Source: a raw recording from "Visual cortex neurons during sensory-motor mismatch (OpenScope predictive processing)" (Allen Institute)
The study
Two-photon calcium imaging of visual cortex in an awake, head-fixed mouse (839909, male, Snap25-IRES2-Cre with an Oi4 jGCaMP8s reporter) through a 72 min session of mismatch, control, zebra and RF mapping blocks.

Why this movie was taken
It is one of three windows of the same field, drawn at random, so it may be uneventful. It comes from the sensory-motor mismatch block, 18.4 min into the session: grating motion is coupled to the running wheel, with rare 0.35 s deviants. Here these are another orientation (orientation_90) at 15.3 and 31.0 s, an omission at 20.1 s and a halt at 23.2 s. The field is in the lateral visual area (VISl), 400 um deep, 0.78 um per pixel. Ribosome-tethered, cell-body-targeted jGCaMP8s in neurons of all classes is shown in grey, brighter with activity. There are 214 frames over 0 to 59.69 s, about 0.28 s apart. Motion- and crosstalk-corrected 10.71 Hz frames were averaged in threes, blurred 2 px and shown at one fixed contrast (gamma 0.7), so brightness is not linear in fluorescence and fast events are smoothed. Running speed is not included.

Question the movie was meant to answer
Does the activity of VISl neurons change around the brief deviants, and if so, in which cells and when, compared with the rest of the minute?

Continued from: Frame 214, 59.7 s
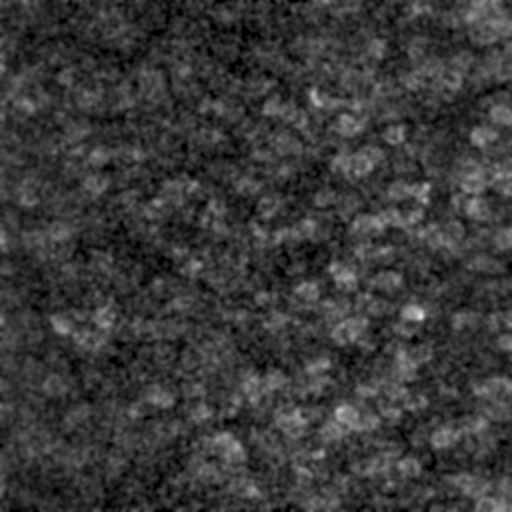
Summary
In VISl, neurons combine visual input from V1 and thalamus with feedback and running signals. When one spikes, calcium enters the soma and jGCaMP8s brightens; pumps and buffers then clear the calcium. Over this minute, small and changing sets of neurons fire while most somata stay near rest. This turnover is present before any deviant, and activity is broader from about 10.4 to 14 s. One small neuron brightens only after the two orientation changes, peaking at 15.7 and 31.4 s. Three neurons switch on together at 20.5 s, just after omission onset, and are near rest by 21.0 s. Separate bouts continue through the halt. Without deviants, activity broadens again from 37.6 s and peaks across the field at 39.8 s, partly because the tissue moves in depth. New groups also switch on at 42.9 and 56.9 s with little or no focal change, then disperse cell by cell. The quietest stretch runs from about 46 to 51 s.

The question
Yes, in a few cells, but not as a clear change of the whole population in this minute. The clearest is the small neuron that peaks about 0.4 s after each orientation change and is otherwise dark. In two other minutes of the session it also brightens at all three orientation changes, including two open-loop ones, and at none of the omissions or halts. This suggests a preference for that orientation rather than sensorimotor mismatch.

Three neurons near rest at 20.2 s are strongly active at 20.5 s, 0.4 s after omission onset. Two of them, the upper and lower, switch on again at the omission in an earlier minute of the same block; random event times rarely give such a match (about 0.2%). The upper one is silent at three open-loop omissions much later in the session, but running and focus may differ there. The lower one also fires without deviants, and the third fires at 40.4 s with none. Stimulus loss, mismatch, the grating's return or accompanying running are all possible. In other work, spiking neurons in mouse visual cortex showed no clear response to omitted images in a detection task (PMC12094227), so this needs repeats.

A neuron near the top switches on at 23.5 s, as the halt ends, but recurs without deviants. Grouped onsets at 42.9 and 56.9 s show that simultaneous firing needs no deviant. Each event type occurs only once or twice here, the matches across minutes were found after looking, and running is unknown.

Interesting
Orientation neuron: one small cell follows every orientation change examined, five of five across three minutes. Orientation tuning is the simplest cause, with novelty as an alternative. Confidence in the link is fairly high, but low on its meaning. Its tuning to repeated, expected gratings of this orientation in a control block would test it.

Omission pair: two neurons about 110 um apart fire together at both closed-loop omissions examined. Stimulus-off drive, prediction error or a running change could explain this. Confidence is moderate. All omissions in the session, matched for running and compared with open-loop playback, would test it.

Field-wide peak without a deviant: at 39.8 s about a quarter of cells rise and the tissue between them brightens, while the focus is displaced. A running or arousal event that also moves the brain is a guess. Confidence is low to moderate. Wheel and pupil records and a depth-shift estimate would test it.

Sustained activity: one lower-field neuron stays more than twice as bright as the field throughout, but dips for a second or more near 13.7, 38.4 to 39.5 and 41 s. This fits tonic firing with pauses, as in some interneurons, over high sensor content, although the later dips overlap focal movement. Confidence is low. Tracking the cell over the session, then identifying its type by post hoc labelling, would test this.

